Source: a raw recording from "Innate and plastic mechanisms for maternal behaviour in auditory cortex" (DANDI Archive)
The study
Pup-naive virgin female mice are co-housed with a mother and litter and tested for pup retrieval every 12 hours. The authors image calcium in excitatory or inhibitory auditory cortex neurons while playing pure tones, pup calls or altered calls, to separate innate sensitivity from effects of experience and oxytocin.

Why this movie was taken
It is one of many recordings made at successive stages (naive baseline, first retrieval, later) to compare responses to sounds. NV47 (C57BL/6) was imaged in vivo at the first-retrieval stage during prototypical pup calls, those with the most common interval between syllables; the session name lists calls 71b, j6a and 61f. Sound times are not stored. One grey two-photon panel shows a calcium indicator (type not recorded) in inhibitory neurons; a cell brightens as calcium rises with firing. The clip runs 0 to 59.14 s (232 frames, about 3.9 per second), from raw frames 963-1196 of 1220, so it is a late excerpt. A 3-frame running mean (0.8 s) and 0.9 px smoothing blur fast events; contrast is fixed; motion and bleaching are uncorrected. Scale unknown; the picture may be rotated or mirrored. It was not chosen for its content and may be uneventful.

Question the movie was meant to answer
Do inhibitory neurons change brightness during the period when prototypical calls are played, and if so which cells, when, and how alike are they?

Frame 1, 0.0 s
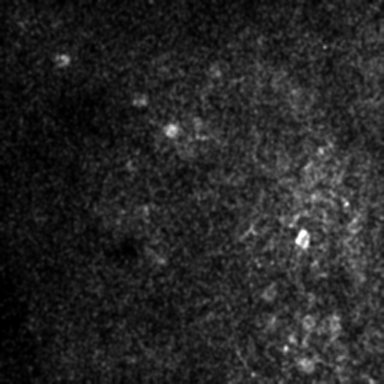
This is auditory cortex in a living, virgin female mouse that has just begun retrieving pups. Only inhibitory neurons carry the calcium indicator, so the excitatory cells that probably fill most of the dim tissue between them go unseen. Interneurons fire when thalamic and local excitatory inputs drive them; spikes open voltage-gated calcium channels, and the indicator brightens and then fades as calcium is pumped out. Their GABA release limits how strongly and when their neighbours respond, and in other work maternal experience and oxytocin shift this balance for pup calls. The recording asks which of these cells respond to prototypical calls, and whether they respond together.

At the start, labelled cell bodies are few and scattered, as expected for a minority population. Several are dim rings with a darker centre, consistent with indicator kept out of the nucleus and fairly low calcium. One compact soma far outshines the others, amid faint dendrite- or axon-like fibres; it may be firing, or simply hold much indicator or be unhealthy, which one frame cannot separate. A few isolated cells are moderately bright. Sound timing is unknown, so this is a starting level, not a confirmed silent baseline.

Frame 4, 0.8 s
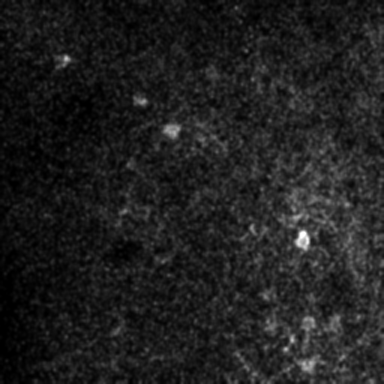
No interneuron soma shows a clear calcium rise over this 0.8 s, so there is no sign yet of a shared response to a call. The brightest soma holds nearly the same level, with a slightly darker core; that fits sustained calcium or simply abundant indicator, and is too short to decide between them. The isolated cells also stay close to their starting brightness.

The fine processes and puncta around and beyond the brightest cell do fade, most clearly in the last part of the interval. Falling calcium in dendrites or axons could do this, because thin processes have little volume and clear calcium quickly. However, thin fibres near the cluster of dim somata become easier to see at the same time, and one isolated soma changes outline without a clear brightening. A small depth shift of the living brain, from breathing or body movement, is therefore the likelier cause: it would swap thin processes in and out of focus while thicker somata stay visible.

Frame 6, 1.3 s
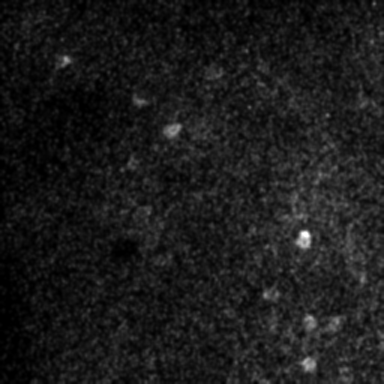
The brain probably keeps moving through the imaged depth, so this interval reveals different parts of the inhibitory network more than a change in its firing. Fine fibres and puncta fade around the brightest interneuron and also among the dim somata below it, including the fibres that had just come into view there. Over the same half second, several cell bodies gain clearer outlines: one between the brightest cell and the cluster becomes a two-lobed soma with a short process, the lowest cluster cell rounds up, and a very faint ring-like soma emerges across the field. Processes leaving focus as somata enter it explains these opposite changes together, which strengthens the earlier reading.

A calcium rise in the newly clear two-lobed cell remains possible, but its changing shape argues against reading it as firing. The brightest soma and the isolated cells show no matching rise, so there is still no shared response that could be attributed to a call.

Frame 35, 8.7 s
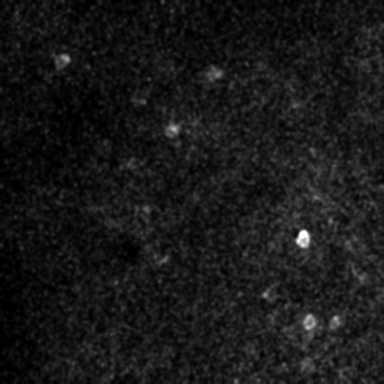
The brightest interneuron now shows its first two convincing calcium transients. Its soma gains about 75% between 1.5 and 2.3 s, until the dark centre is nearly lost, fades to a dimmer ring by about 5-6 s, then climbs again to a second peak near 8 s and is already declining at 8.7 s. Its outline barely moves, so bursts of spikes, followed by calcium extrusion and buffering over a few seconds, explain this better than a depth shift. This weakens the earlier idea that it is only indicator-rich or unhealthy, although its baseline may still be high.

The outer cell of the cluster brightens with it both times, by about half, reaching its peaks at 2.3 and 8.2 s. Its ring-shaped neighbour follows a different course, rising at 4-5 s and again at 8.7 s, so the match is selective and could mean shared excitatory input. The second rise is less certain, because two faint isolated somata also reappear around 7.5-8.5 s, as a better focal plane would produce.

The lowest cluster cell fades steadily until about 6 s and stays dim, from falling calcium or loss of focus. Inhibitory activity is therefore uneven between cells, and without sound times neither rise can be tied to a pup call.

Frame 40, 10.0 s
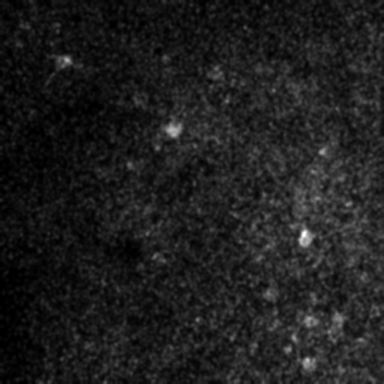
The brain probably shifts through the imaged depth again, and this time the tissue between the interneurons also brightens. The haze and fine processes around the brightest interneuron gain nearly half between 9.2 and 10.0 s, reaching their highest level since the fade at the start of the clip. Calcium entering inhibitory dendrites and axons could do this, as could a plane richer in processes; the similar look of the two moments suggests that the tissue returns to much the same state.

Over the same time the brightest interneuron steadily dims and its soma narrows, while the sharp ring-shaped cluster soma blurs into a faint patch. The lowest cluster cell returns, and the soma far across the field gains thin, dendrite-like processes. Calcium clearance after the second rise could dim the brightest cell, but would not explain new processes and changed soma outlines elsewhere, so movement contributes.

One isolated central soma brightens by more than half and is brightest at 10.0 s with little displacement. It may be firing, but it rises with the haze, which leaves that unproven.

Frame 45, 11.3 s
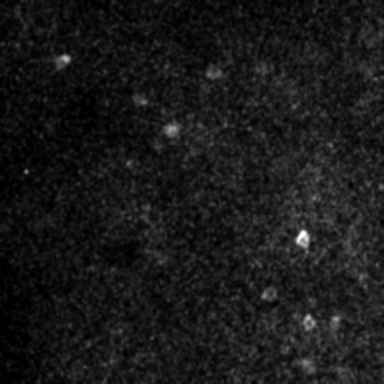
The network comes back from the brief disturbance near 10 s rather than firing together. The haze and fine processes peak at 10.5 s and are back to their usual level by about 11.5 s, roughly a second later, which suits either calcium clearing from thin inhibitory processes or the tissue returning to its former depth.

The change of depth is real at least in part. From about 10.5 s two cluster somata sharpen into rings with dark, indicator-poor nuclei, as expected when the imaged plane cuts through the middle of the cell bodies, and the faint isolated soma reappears. Meanwhile the lowest cluster cell fades and the far soma loses its dendrite-like processes. The brightest interneuron recovers only slightly, staying well below its peaks near 2 and 8 s, so refocusing of this kind changes it far less than those rises did.

The central soma dims together with the haze; calcium clearance is possible, but focus may explain that too. No call response can be separated from movement here.

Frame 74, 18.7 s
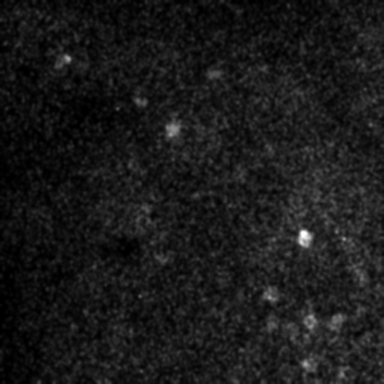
The brightest interneuron fires again late in these seven seconds, while the rest of the inhibitory network stays uneven and mostly quiet. Its soma sits at a moderate level, dips at about 15.4 s, then gains nearly 80% by 16.9 s and is back near its starting level by 17.7 s. A short burst of spikes, followed by calcium clearance, fits this rise and fall of about two seconds. The outer cluster cell rises with it from a lower start, by about half over its level at 15 s, but that change is small for so dim a cell. The ring-shaped neighbour falls slightly at the peak.

The brightest cell's cytoplasm brightens at 16.9 s while its dark nucleus stays plainly open, so the calcium rise does not need the nucleus to fill. The nucleus looks filled at some moments and open at others, probably because small depth shifts cut the cell through or beside it. On its own, losing the dark centre is therefore weak evidence of firing.

A faint soma beside the cluster appears by 13.8 s, nearly vanishes at 17.4 s and returns weakly, so it may be crossing focus. Calls could still evoke small or brief responses hidden by motion and averaging.

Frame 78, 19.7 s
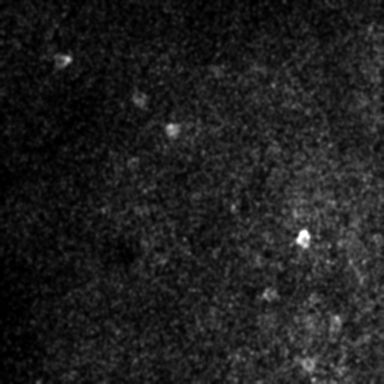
The network probably slips to another depth again, but inhibitory processes and the brightest interneuron may also be gaining calcium. Over the second, the sharp ring-shaped cluster soma blurs into a diffuse patch and a faint soma far from the cluster fades. Meanwhile a thin fibre sharpens beside the brightest cell, and two isolated somata broaden from small caps into fuller cell bodies. Gains and losses spread across unconnected cells suit movement better than a shared somatic response.

The brightest cell's cytoplasm grows brighter from about 19.5 s as its dark nucleus reopens. A plane through the cell's middle could produce both changes. However, around 10-11 s this cell and cluster somata dimmed and recovered together; now it brightens as the ring-shaped soma is lost. That breaks the simple pairing, so either the tissue moves differently this time, or spikes are adding calcium.

Haze in the tissue around these cells rises by about a third and is still climbing. It resembles the rise near 10 s, so it may be renewed activity in inhibitory dendrites and axons, a repeat of the same small movement, or both.

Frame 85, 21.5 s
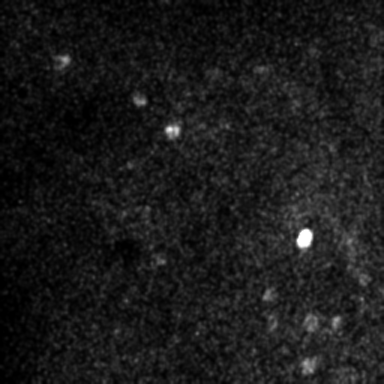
The brightest interneuron is now probably firing, because its brightening continues across different focal positions. Its soma climbs from 19.7 s, fills its dark centre by about 20.5 s and stays uniformly bright to 21.5 s, with little displacement. The cluster's ring-shaped soma is still blurred when this rise begins and re-forms only around 20.7-21 s, so one focus change does not easily explain both. Refocusing may still add to the later part, and display saturation hides the peak.

The haze around the cluster and brightest cell peaks at 20.2 s, then thins over about a second. This is its third peak, after the start of the clip and 10.5 s, so the peaks fall roughly 10 s apart. Such regular timing would suit a repeated sound that excites inhibitory dendrites and axons or triggers a small body movement, although three occasions are few. Because the haze fades while the brightest soma stays high, it is not simply that cell's glow.

The central isolated soma brightens later, by 21.2-21.5 s, becoming two-lobed; the shape change leaves firing uncertain. No synchronous somatic response is established.

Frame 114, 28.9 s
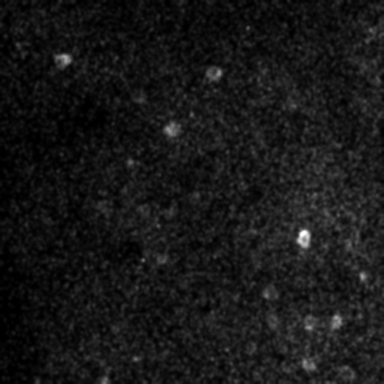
Three interneurons now fire in sequence, giving the strongest evidence of calcium transients so far. The brightest cell, already high, peaks at about 21.8 s. The outer cluster soma starts to rise near 22.0 s and is about three times brighter by 22.8 s, without moving, while the ring-shaped soma beside it barely changes; refocusing would not readily affect one neighbour so selectively. A small soma between the cluster and the brightest cell, farther to the side, is faint until 22.5 s, then rises about fourfold to near saturation at 23.6 s and has mostly faded by 25 s. A second burst lifts the outer cell again at 25.3 s as the lateral cell declines.

The brightest interneuron stays saturated until about 24 s, and nearly so to 25.3 s, then dims and regains its dark nucleus by 26.4 s, with cluster somata still visible. This slow decline favours repeated spiking followed by calcium clearance over stable, abundant indicator alone.

A stagger of about a second between cells could reflect shared excitation filtered by each cell's own inputs, or independent firing. Two isolated somata also brighten at 25.1-25.6 s, as firing or refocusing would produce. The response is not network-wide or assignable to calls.

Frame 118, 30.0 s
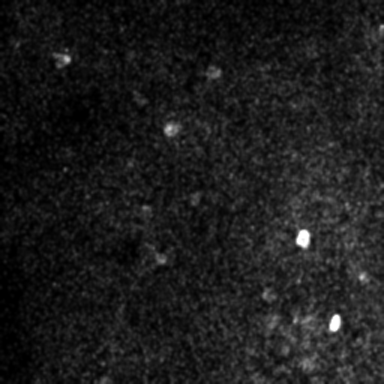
Two interneurons now fire nearly together. The outer soma of the cluster, dim at 29.2 s, starts to brighten at 29.4 s and by 30.0 s is more than three times brighter and saturated, while the brightest interneuron gains about half over the same frames and its dark nucleus fills in. A rise this fast fits a burst of spikes letting calcium in faster than it can be pumped out. The adjacent ring-shaped soma blurs instead, so the response is selective.

The small lateral soma joins weakly, gaining about two thirds by 30.0 s, and the central soma changes little, so this is not a network-wide response. The tissue between the cells also changes: thin fibres appear and the haze gains about a third, one isolated soma loses its ring and another emerges at the field edge. That may be calcium in active inhibitory processes, a small shift, or both, but refocusing alone would hardly make one soma so much brighter.

Shared excitation is plausible, from a call or from arousal, since body movement activates some cortical interneurons in other work [PMC8058405]. The averaging hides which cell leads.

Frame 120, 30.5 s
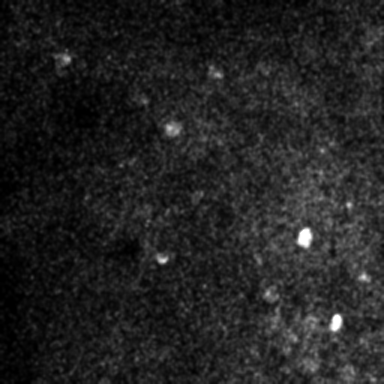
The two interneurons that rose together keep high calcium, so they are probably still firing or have not yet cleared the calcium from their burst. The outer cluster soma stays saturated through 30.5 s, and the brightest interneuron loses the last trace of its dark nucleus by 30.2 s. Saturation blurs the exact peaks, and a half-second plateau cannot separate continued spiking from slow calcium removal.

A third, isolated interneuron across the field from them probably joins the response. It has been a faint crescent, brightens steadily from about 29 s, and by 30.5 s is close to three times its level at 29.2 s, keeping its place and its crescent shape, as expected of cytoplasm beside an indicator-poor nucleus. The thin process beside it fades and most cells shift slightly the same way, so movement may add to the gain.

Haze spreads strongly around the brightest cell, up about a third from 30.0 s. This is again about 10 s after its last large peak at 20.2 s. Active inhibitory processes would explain it, as would movement to a plane richer in them. The small lateral soma gains a little more, and the other isolated cells barely brighten.

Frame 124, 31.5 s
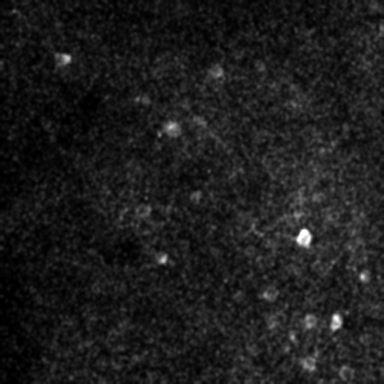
The two interneurons that rose together are now clearing calcium, the outer cluster cell faster. It starts to lose brightness by 30.7 s, shows an uneven, paler interior by 31.0 s and is clearly dimmer at 31.5 s. The brightest cell keeps strong cytoplasmic signal, and its dark nucleus only partly reopens from about 31.0 s; continued spiking or slower calcium removal could explain the lag. The isolated crescent-shaped soma peaks at 30.7 s and has lost about a third by 31.5 s, so it behaves like a brief transient of its own that trails the pair.

The haze reaches twice its level before the burst at 30.7-31.0 s, then falls steeply. Large peaks have now come at about 0, 10.5, 20.2 and 30.8 s, close to every 10 s, as a repeated sound would give. At this peak two compact spots and fibres seen at the start of the clip return to view, and a long, straight process appears beside the central soma, so the brain probably moves to much the same plane each time. Inhibitory processes may also gain calcium then, since the fibres grow brighter while most somata stay visible.

By 31.5 s the cluster's ring-shaped soma has re-formed, as it was before the burst, yet the outer cell remains far brighter than it was then. That strengthens the case for a real calcium rise rather than refocusing.

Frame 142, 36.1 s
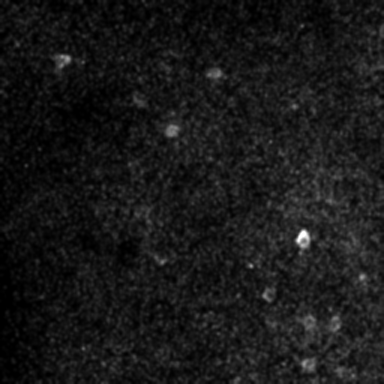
The outer cluster interneuron clears the calcium from its large burst, then probably fires once more on its own. It dims almost to baseline by 32.8 s, rebounds by about 70% at 33.5 s, and declines again to a faint ring by 36.1 s, no brighter than the ring-shaped soma beside it. The rebound begins before the ring-shaped, central and lowest somata brighten together at about 34.3 s, so refocusing may prolong it but does not readily start it. A few extra spikes are the simplest cause.

The brightest interneuron takes little part in the rebound. It stays near saturation until about 35.3 s, then its cytoplasm dims modestly and its dark nucleus shows clearly. Continued firing, or more indicator slowing its calcium clearance, could explain the lag. The different courses show that the two cells are not locked together after a shared rise.

The small lateral soma holds about twice its usual level until 33-34 s, then weakens by half. The soma between it and the cluster alternates between cap and ring, probably through small depth shifts, and no new shared response appears.

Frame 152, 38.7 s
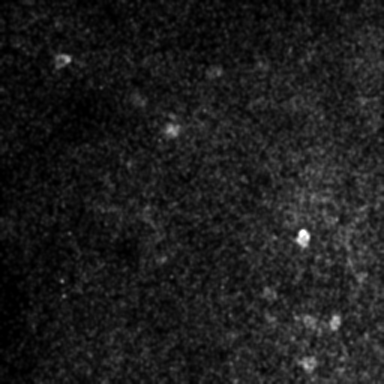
The two interneurons that fired nearly together at about 30 s are probably gaining calcium together again, more slowly and weakly. The brightest cell first dims to about 37.4 s, then gains nearly a third by 38.1-38.7 s, and its dark nucleus is largely filled. The outer cluster soma is faint until about 37.4 s, then brightens by about three quarters to 38.1-38.4 s, remaining well short of its earlier saturation. A few spikes could produce this modest rise, while the ring-shaped neighbour stays dim and blurs.

Another paired rise, after those near 2, 8 and 30 s, makes common excitation more plausible, although the sizes and declines have differed. The rises are also irregularly spaced, so they do not follow the roughly 10 s rhythm of the haze.

Haze and a thin fibre begin to appear near the brightest cell only from about 38.4 s, after the outer cell is already bright, so neither focus nor a general brightening of inhibitory processes starts this rise. Calls, or arousal linked to movement, remain possible causes.

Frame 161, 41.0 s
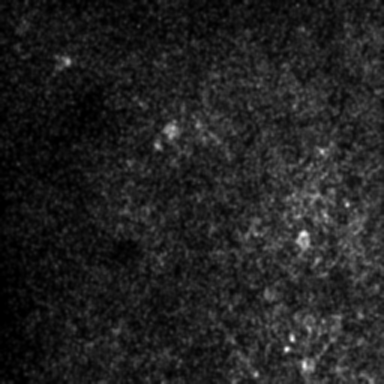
The paired interneurons clear the calcium from their modest rise while the surrounding tissue brightens twice. The brightest cell dims progressively from about 39.2 to 40.5 s and its dark nucleus reopens by about 39.9 s. The outer cluster soma weakens over the same period, with no fresh burst in either. The ring-shaped soma beside the outer cell stays visible, even sharpening around 39.9 s, so loss of focus alone explains the paired decline poorly. Falling together this time modestly supports common excitation.

The lowest cluster cell rises sharply instead, by about half from 38.7 s, and peaks at 39.2-39.4 s as the haze around it peaks. Its soma then looks triangular, with a long process leaving it, probably a dendrite. Firing that fills soma and dendrite could do this, or a plane that happens to contain both.

By 41.0 s the haze climbs again, fine fibres and puncta appear around the brightest cell, two compact bright spots emerge near the lowest cluster cell, and a small companion appears beside the central soma. Faint somata elsewhere vanish and the outer cluster cell nearly disappears. The simultaneous loss of somata shows a new depth, so the outer cell's final drop is not evidence of faster clearance, although calcium in inhibitory processes may add to the brightening.

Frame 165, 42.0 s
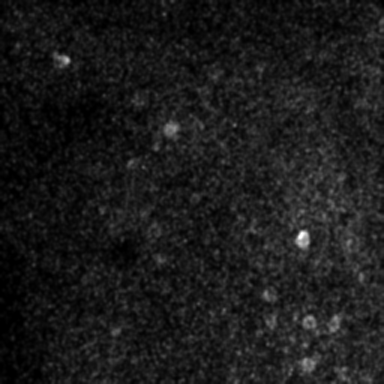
The brain most likely completes a brief depth excursion, probably with a burst of calcium in inhibitory processes, and the network settles back by 42.0 s. Neurites are clearest at 41.2-41.5 s: a branched fibre lies beside the brightest interneuron, and a thin process, probably a dendrite, seems to leave its soma. These fade by 42.0 s, as do the two compact spots near the lowest cluster cell. Meanwhile the ring-shaped soma re-forms from 41.5 s, and the outer cluster cell and a fainter neighbour reappear by 41.7 s. Calcium clearance could dim neurites, but not restore ring-shaped somata on cue.

The same branched fibre and spots were in view at the start of the clip, and the peak at 41.2 s again falls about 10 s after the one at 30.8 s. A recurring excursion to the same plane fits neither single breaths nor random movement. A repeated sound could cause it, since tones can trigger small body twitches in mice [PMC13326863]; it could also excite inhibitory neurites directly, and the movie cannot separate the two.

The outer cell returns only moderately bright, so its near-disappearance was indeed largely focus. The brightest soma widens, brightens and mostly fills its nucleus by 42.0 s; refocusing could explain this, though new spiking remains possible.

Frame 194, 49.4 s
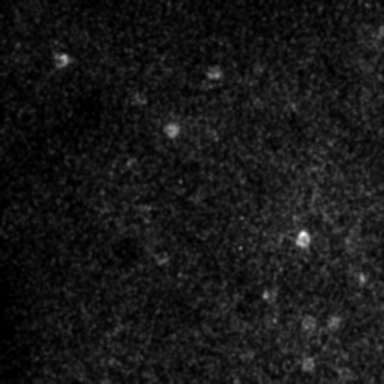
The brightest interneuron and the outer cluster cell probably fire together again, briefly. The brightest is dimmest at about 46.9 s and gains some 70% by 48.1 s; the outer cell starts to rise about half a second later, gains some 60-70% and peaks in the same frame. Both fall back by 49.2 s. A burst of spikes over about a second, then calcium clearance, fits this course. Their ring-shaped neighbour instead blurs and stays faint, so simple refocusing fits poorly. There is almost no haze this time, so the pair can rise without the tissue brightening or shifting much, which strengthens the case for shared excitation.

The small lateral soma follows its own course. It rises about threefold between 42.0 and 44.3 s, about 3 s after the haze peak at 41.2 s, and falls to baseline by 45.8 s, while the brightest cell changes little and the outer cell gains slightly. Its large rise at 23.6 s also came about 3 s after a haze peak. It stays modest when the pair peaks, which suggests separate inputs.

Around 45.6 s several somata weaken and a curved fibre appears at the field edge, so the pair's initial dimming is partly movement. The isolated soma far from the cluster, alternately faint and clear, probably also crosses focus.

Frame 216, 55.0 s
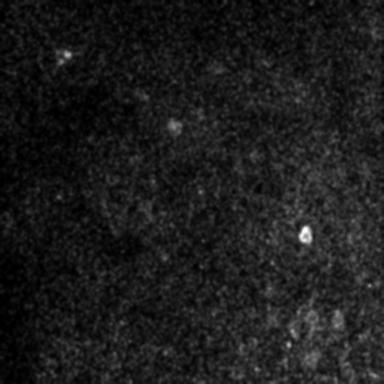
The inhibitory network shows no new paired burst, and the brain slips sideways and probably in depth at the end. The brightest interneuron rises by about half to 51.7 s and eases slowly, while the outer cluster cell stays at its faintest until then. The outer cell alone brightens briefly at 52.5-52.7 s, about twofold. The ring-shaped soma beside it sharpens and brightens in the same frames, so that blip is as likely focus as firing. The two cells therefore also change separately, and any shared excitation acts only intermittently.

No haze peak appears around 51-52 s, where the roughly 10 s series would place one. Whatever drives it, the tissue does not respond on every cycle, or the drive is absent this time.

The small lateral soma dips at 49.9 s, brightens again at 50.7 s and fades by 53.0 s, as the soma between the brightest cell and the cluster fills out, to its fullest at 53.0-53.3 s. Calcium clearance could explain the fading, but these opposite changes also fit slow drift.

By 55.0 s that middle soma and an isolated one nearly vanish, a curved process and a compact spot appear beside the cluster, and the remaining cells have shifted together. The losses are therefore weak evidence of reduced firing, and no call response is evident.

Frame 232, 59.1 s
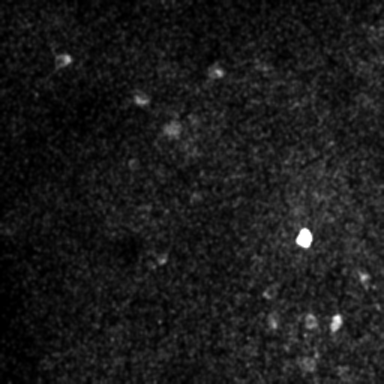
The two paired interneurons fire together again, while the brain also returns from its displaced position. The brightest cell is at its dimmest around 55.8-56.3 s, with an open nucleus, then more than doubles by 57.1 s and is saturated from about 57.6 s on. The outer cluster cell rises more slowly from about 57 s and is at its brightest, about twice as bright, at 58.9-59.1 s, so calcium is still high when the clip ends.

Refocusing clearly contributes: by 57.9 s the middle soma, small lateral soma and several isolated somata reappear. Yet the ring-shaped neighbour sharpens with little brightening, whereas it blurred during the stronger paired rise at 30 s. The pair therefore rises under different focal changes, which strengthens the case for shared excitation. An isolated soma far from the pair climbs nearly threefold over the same two seconds, and it was also bright around 25 s, when the brightest cell was high; it may share the input, though focus adds to its gain. The small lateral soma also grows brighter by 59.1 s.

The paired rises have come at about 2, 8, 30, 38, 48 and 58 s, too irregularly for a fixed rhythm, which suits arousal, movement or internal drive at least as well as repeated sounds. Without sound times, this cannot be called a pup-call response.

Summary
Auditory cortex interneurons fire when thalamic and local inputs excite them. Calcium then enters and is cleared over seconds, while the GABA they release restrains neighbouring cells. In this mouse, activity was sparse and uneven. One interneuron stayed far brighter than the rest, yet was not steady: it rose at 2.3, 8 and 17 s, strongly at 20-25 s, and again at 30, 48 and 57 s. The outer cluster cell rose with it at 2.3 and 8 s, at 30 s (more than threefold in under a second), weakly at 38 and 48 s, and from 57 s until the clip ended. At 22-24 s three cells peaked in turn: the brightest, the outer cell at 22.8 s and the small lateral soma at 23.6 s. The outer cell also fired apart from its partner, at 25.3 and 33.5 s. Separately, haze and fibres around the cells swelled at about 0, 10.5, 20.2, 30.8 and 41.2 s, each peak lasting 1-2 s. Depth shifts near 41 and 55 s swapped somata for neurites.

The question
The movie answers this partly. Some inhibitory neurons do change brightness: the brightest cell, the outer cluster cell and the small lateral soma clearly, an isolated crescent-shaped soma once at 30.7 s, and the central soma and lowest cluster cell less surely. They are only partly alike. The brightest and outer cells remain correlated (about 0.4) after changes shared with other cells, haze and focus are removed, but their sizes and declines differ, and the lateral soma follows its own course. The ring-shaped neighbour shows no change separable from focus.

Whether calls cause any of this is not settled, because sound times are missing. The best candidate for a sound-linked event is the haze. Its peaks recur every 10.2 s (40 imaging frames), and at the same point of that 40-frame cycle in two other recordings from this mouse, so it is probably locked to the stimulus schedule. It may be calcium in inhibitory dendrites and axons, a small sound-triggered movement [PMC13326863], or both. Cell-body bursts of the pair do not follow that rhythm, so they are probably not simple call responses.

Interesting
1. The haze keeps a 10.2 s rhythm for five cycles, skips the next, due at about 51 s, and has extra peaks at 25 and 39 s. Inhibitory processes may respond to each sound more reliably than cell bodies do, or each sound may make the mouse twitch. I am confident of the rhythm, moderately that it follows sound, and unsure of the mechanism. Logged sound times with a static red marker, in sound and silent trials, would separate these.

2. The brightest and outer cells rise together at irregular intervals, beside a neighbour that does not follow. They may share excitatory input or belong to one interneuron subtype. I am fairly confident that they co-activate, but not of the cause. Motion-corrected traces aligned to sound, running and pupil records, then staining for parvalbumin, somatostatin and VIP, would test this.

3. The lateral soma's two large rises, at 23.6 and 44.3 s, each came about 3 s after a haze peak. It could respond late in a trial, but two events may be chance, so my confidence is low. Averaging the whole recording over the 10.2 s cycle would show whether the delay repeats.

